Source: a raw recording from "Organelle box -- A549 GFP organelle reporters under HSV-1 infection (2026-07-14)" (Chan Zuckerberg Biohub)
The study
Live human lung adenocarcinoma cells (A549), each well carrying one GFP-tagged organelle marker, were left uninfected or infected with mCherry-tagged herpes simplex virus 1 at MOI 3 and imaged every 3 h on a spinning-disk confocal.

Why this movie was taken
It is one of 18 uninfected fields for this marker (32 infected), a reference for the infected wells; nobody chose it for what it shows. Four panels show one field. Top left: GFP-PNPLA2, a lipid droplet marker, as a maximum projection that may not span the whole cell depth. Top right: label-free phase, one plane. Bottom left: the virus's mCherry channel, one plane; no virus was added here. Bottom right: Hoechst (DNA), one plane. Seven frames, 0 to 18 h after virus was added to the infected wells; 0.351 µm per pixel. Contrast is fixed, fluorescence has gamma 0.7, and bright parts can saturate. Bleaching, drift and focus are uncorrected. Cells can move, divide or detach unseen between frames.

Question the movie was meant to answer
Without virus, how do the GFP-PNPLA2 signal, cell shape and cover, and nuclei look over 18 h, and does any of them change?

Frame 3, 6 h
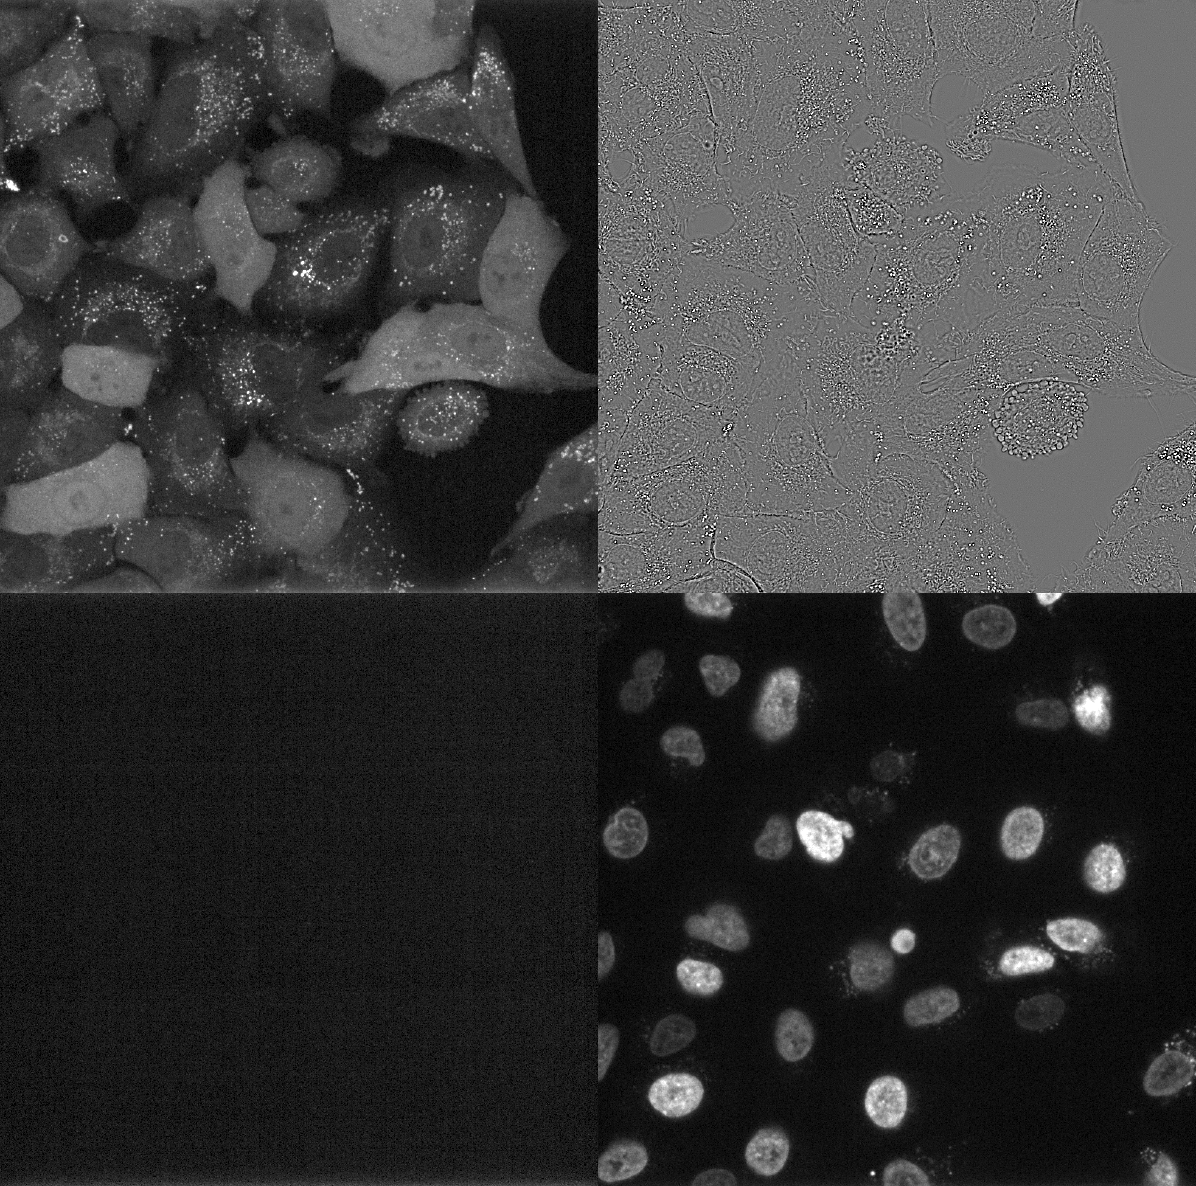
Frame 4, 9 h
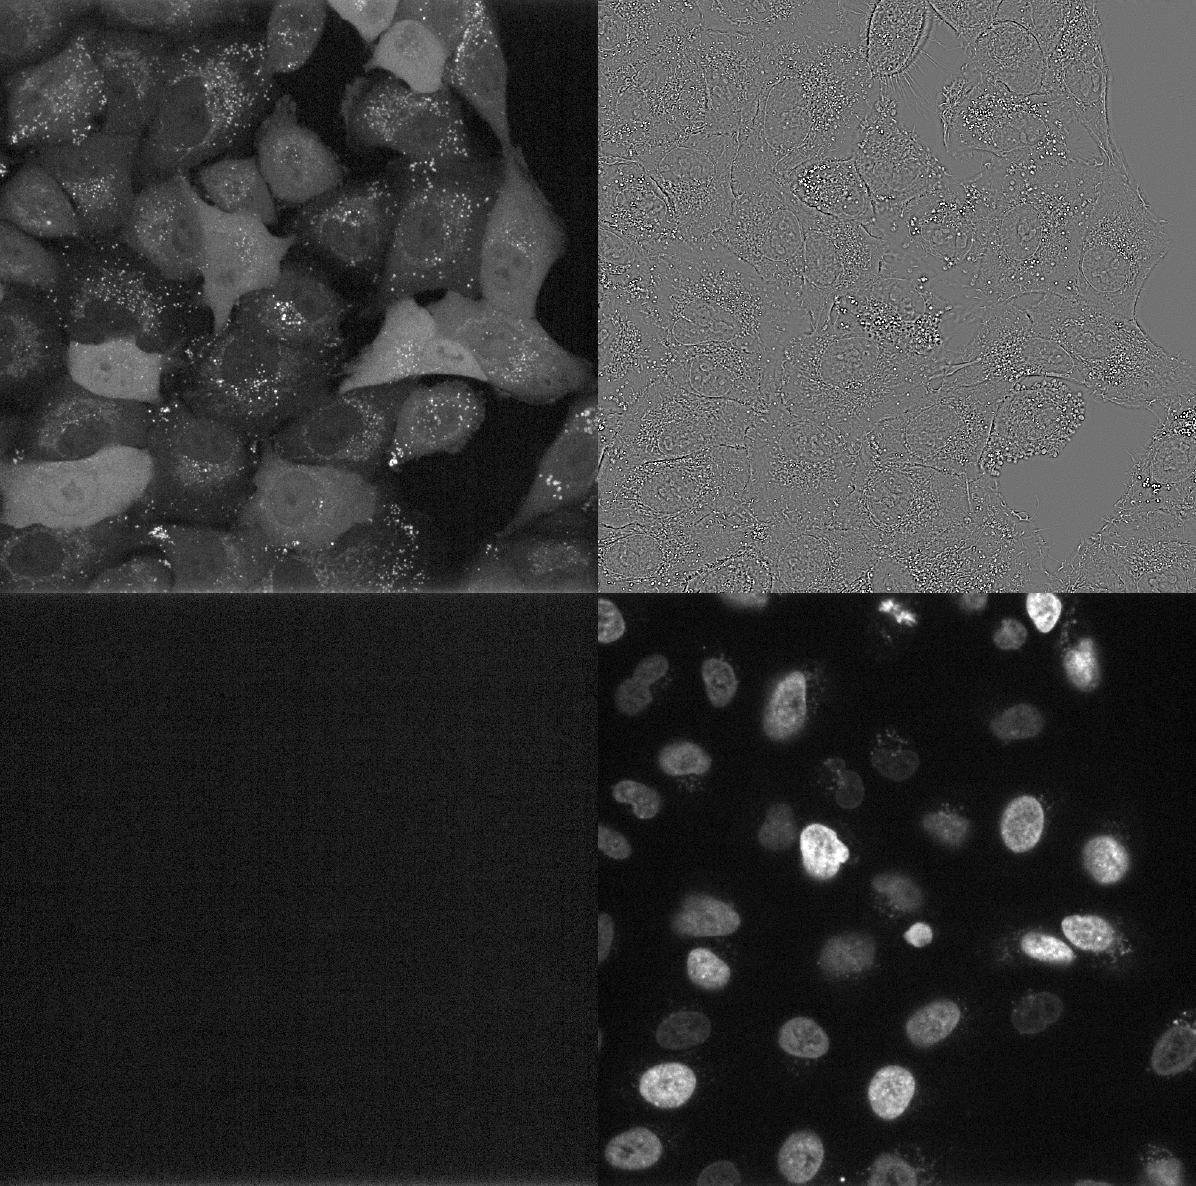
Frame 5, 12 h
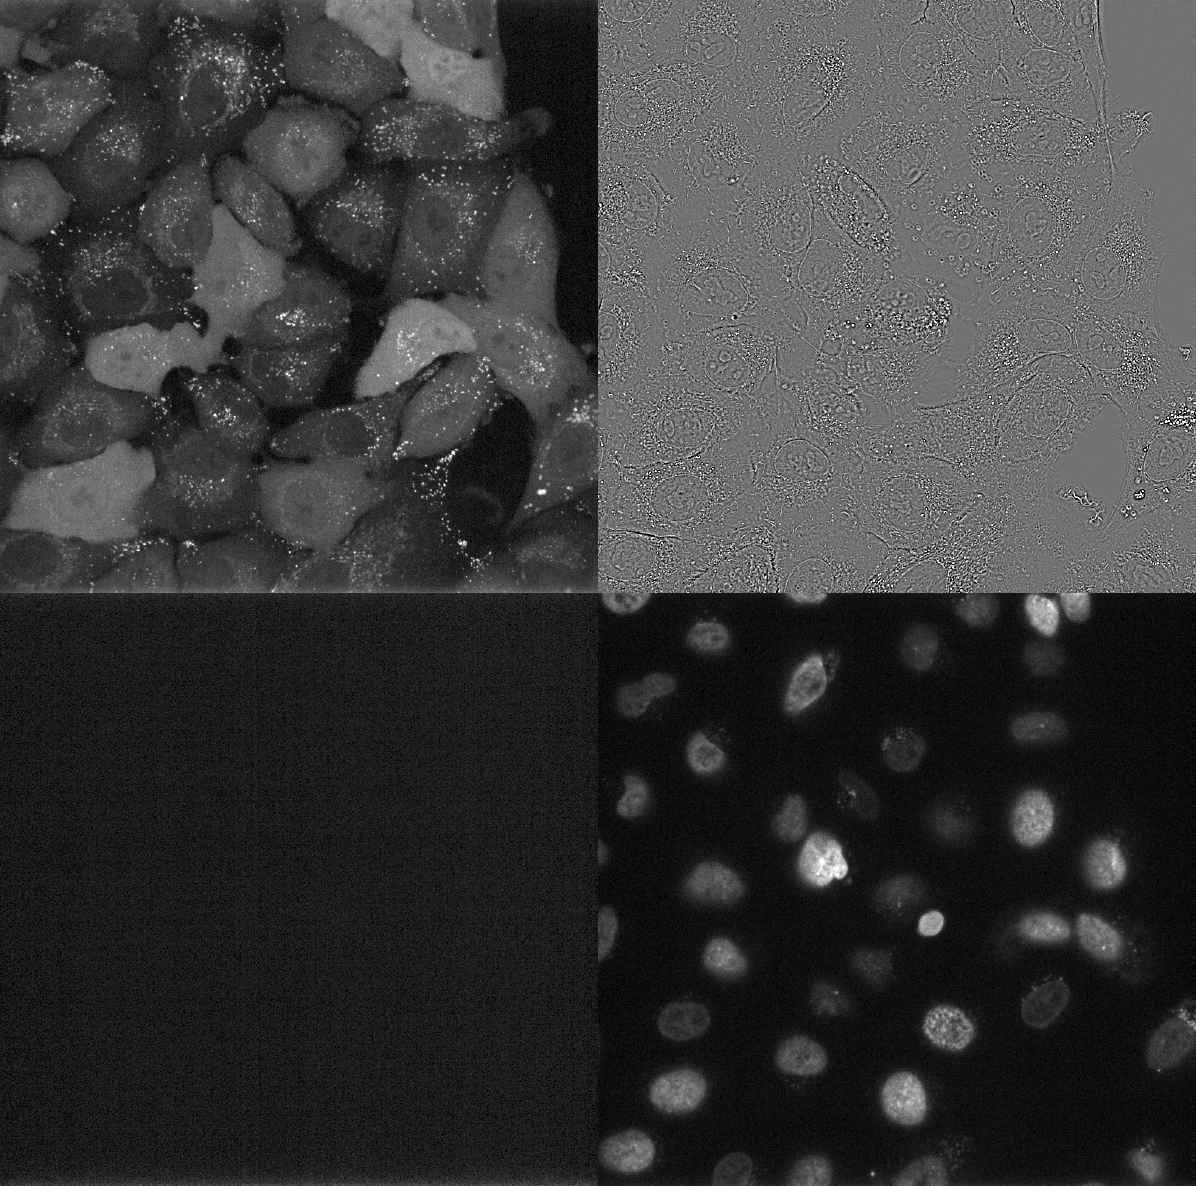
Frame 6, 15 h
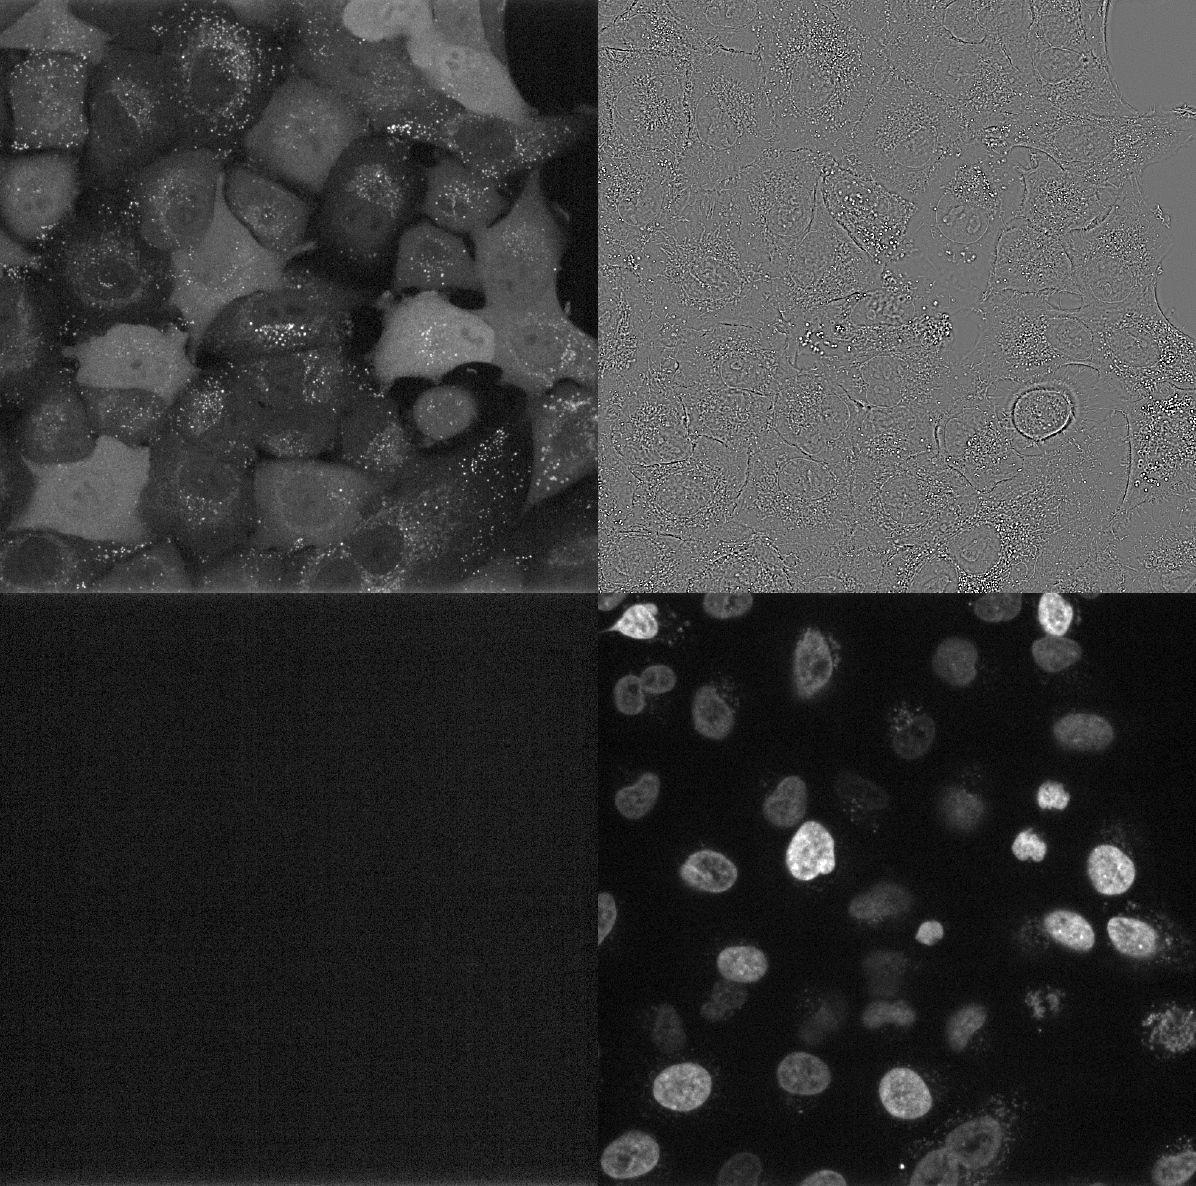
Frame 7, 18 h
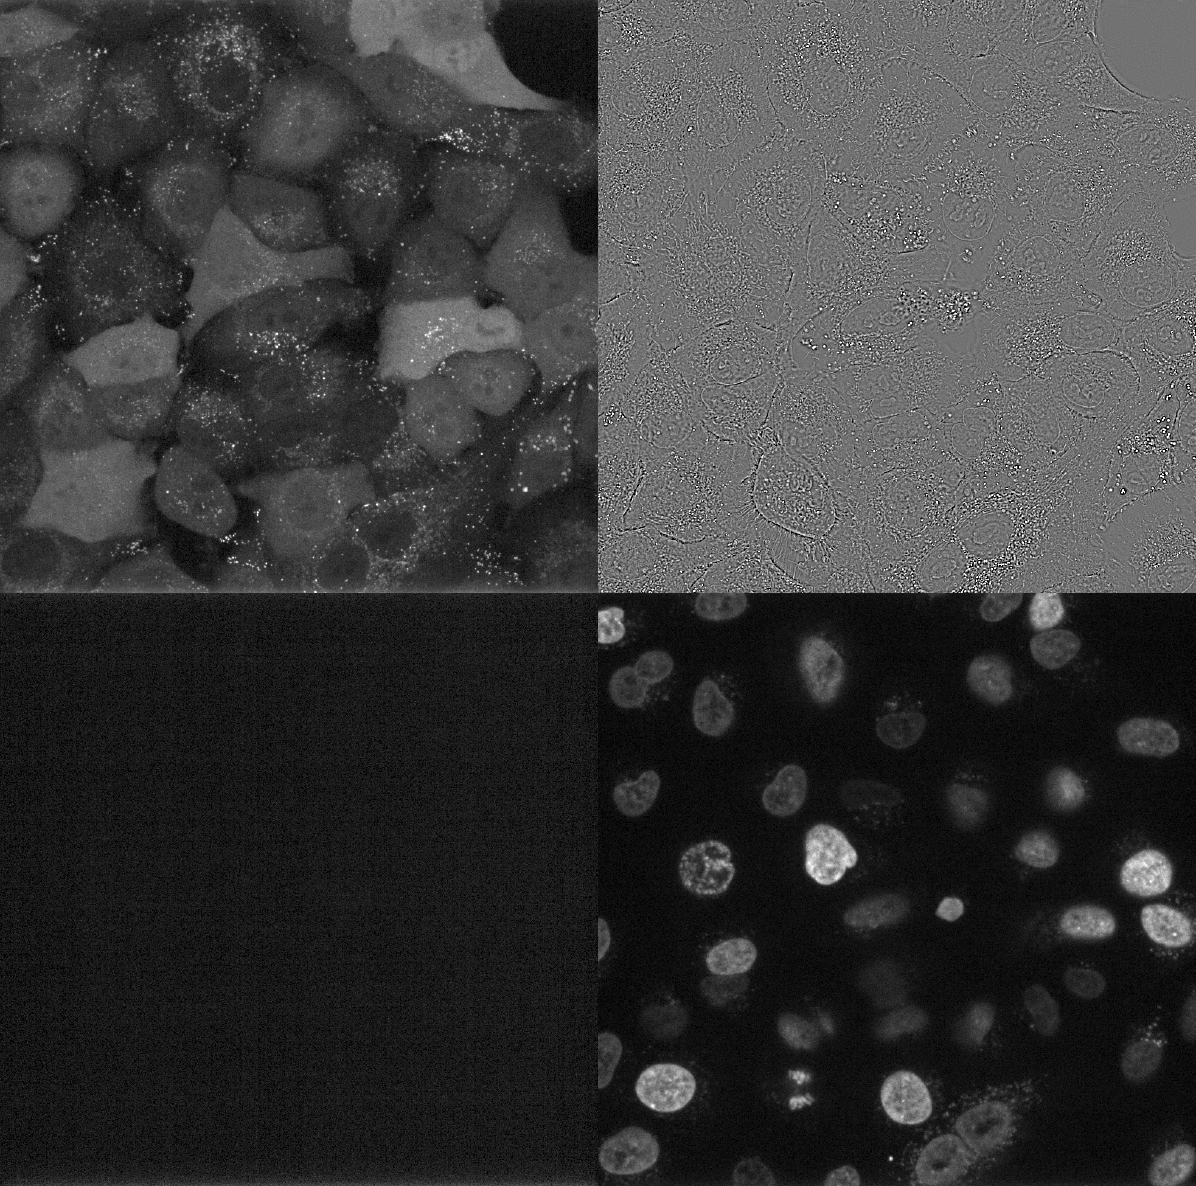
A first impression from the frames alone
Strong GFP-PNPLA2 puncta drop around mitosis and do not return in either daughter. Seen: about 30 strong puncta in the flat cell at 12 h, only a few in the round cell at 15 h, and far fewer than the parent in both flat daughters at 18 h, over a retained diffuse pool. Rounding could lift droplets out of the projected depth at 15 h, but this is a weaker explanation once the daughters are flat. Because both daughters lack puncta, unequal sharing between sisters is unlikely. Inference: droplets were consumed or shrank, or the lipase left their surface around division. Other probable daughter pairs kept puncta, so this would not be a general rule.

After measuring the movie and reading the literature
Lipase dots fade in one dividing cell
In one uninfected lung cancer cell the bright dots of the fat-splitting enzyme PNPLA2 had mostly gone by the time it rounded up to divide and were still sparse in both daughters, but none of five other dividing cells lost as much by that stage, daughter pairs varied widely, and bright dots faded across every field measured.

PNPLA2 (ATGL) is a triglyceride lipase found free in the cytoplasm and on lipid droplets, so a GFP punctum reports droplet-bound lipase rather than fat itself. What cannot be tested here comes first: there is no lipid dye and no 3D stack, so cause is open, and the maximum projection could hide some puncta in the round cell.

The lineage is real: an interphase cell at 0-12 h, condensed chromosomes in a round body at 15 h, two flat daughters at 18 h. In hand outlines with gamma undone it held 43-60 clear puncta for 12 h, then 10, then 9 and 3 in the daughters; spot signal went from 85-100 to 9, then 18 for both, with diffuse GFP unchanged. Excluding the rim gives the same drop, and few counted peaks are noise.

The strongest claim kept is that 1 of 6 mitotic cells had lost most of its puncta while chromosomes were condensed. The other five kept 0.44-1.04 of parental signal against 0.23. In a same-circle test, 0 of 19 single-nucleus tracks from 9 h and 0 of 25 from 12 h lost as much spot signal as the target.

Several measurements go the other way. Strong puncta fade in all four uninfected fields, and 12 h is a high point; from 9 h the target still falls to 0.21 against 0.82 for the rest of its field. By strong-punctum count, 1 of 19 and 2 of 25 tracks fell as far, and larger daughter circles bring the target to 0.37-0.46, within the range of others. Some field windows fell to 0.27. Two of nine other lineages fell as far from parent to daughters. The disc around the cell shows no net loss of dots from 9 h. Phase granules stayed dense in the round cell, so phase does not show droplets going when the GFP dots went.

A second lineage in this field kept 33 strong puncta just after division and had 6 three hours later. Its loss is similar in size but later, so the timing is not tied to chromosome condensation.

"Do not return" means within about 3 h, on one frame. Lipolysis, lipase release and shrinkage are untested; GFP-ATGL is known to have a cytosolic pool and regulated droplet localisation, so loss of puncta need not be loss of lipid.

No paper accompanies the record. The nearest opened is PMC6469922, on cell-cycle dependence of droplets in NIH 3T3 cells; only this single live lineage is left as new. Low interest until stacks with a neutral-lipid dye are scored over many divisions.

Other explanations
1) Field-wide decline (bleaching, nutrients, crowding) plus a bright 12 h frame: seen, explains part; 0.21 from 9 h against 0.82 for the rest of the field is not explained, although count-based and window measures overlap. About 0.2 as main cause.
2) Depth or focus: the maximum projection may not span the cell and could hide puncta at 15 h. Against: a rounded metaphase cell in B_5_5 still showed 20 of 46 strong puncta, and the 18 h daughters look flat. Not testable without stacks. About 0.12.
3) Neighbours' dots counted as the parent's, or rim dots left behind: rim exclusion still gives 37 to 7. Dots >0.12 within 90 px went 93 (9 h), 147, 93, 90 (18 h): the fall from 12 h is against pure relocation, but there is no net fall from 9 h, so relocation is not excluded by this test because other cells enter the disc. About 0.08.
4) Unequal sharing or dilution between sisters: against, both are sparse and their summed count falls.
5) Dispersal into dots below detection: not excluded; overlaps with the best explanation.

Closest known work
Nearest: PMC6469922 (opened, passages). NIH 3T3 lipid droplets rise in number and disperse in S phase and become symmetrically polarised towards metaphase. Same: droplet number and position change with the cell cycle in mammalian cells. Different: fixed synchronised cells, BODIPY, no lipase reporter, no live lineage; loss through mitosis is not in the passages read. Left as new: only one live lineage losing GFP-PNPLA2 puncta before its sisters separate.
PMC11721518 (opened, passages): GFP-ATGL has cytosolic and droplet-bound pools and its droplet localisation depends on nutrients and DFCP1; supports redistribution as possible; mitosis not in the passages returned.
PMC5407891 (opened, passages): droplet-laden 3T3-L1 cells filmed dividing; no measured loss in the passages read.
PMC6922317 (opened, passages): holotomography of droplets, and separately whole-cell dry mass falling through mitosis; no droplet loss at mitosis in the passages read.
PMC9561781 (not opened, abstract only): PLIN2-coated droplets disturb spindles in Trip13-depleted liver cancer cells.

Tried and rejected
Rounding as a sufficient explanation: weakened, because other condensed or rounded cells keep puncta.
Edge contamination: rejected by eroded masks. Noise peaks: rejected by the negative-minima control.
A general mitotic rule: rejected (0 of 5 at the mitotic stage; mixed daughters).
Phase as a droplet counter: GFP puncta sit on phase-bright spots only weakly, with about 1 px offset; not decisive.
Disc budget as a relocation test: inconclusive.
Fixed circles are approximate, mix in neighbours and under-count the large 12 h parent; automatic tracks include at least one dividing cell. In A_5_8 one crowded lineage rose to 3.15 because of neighbours and is not informative.

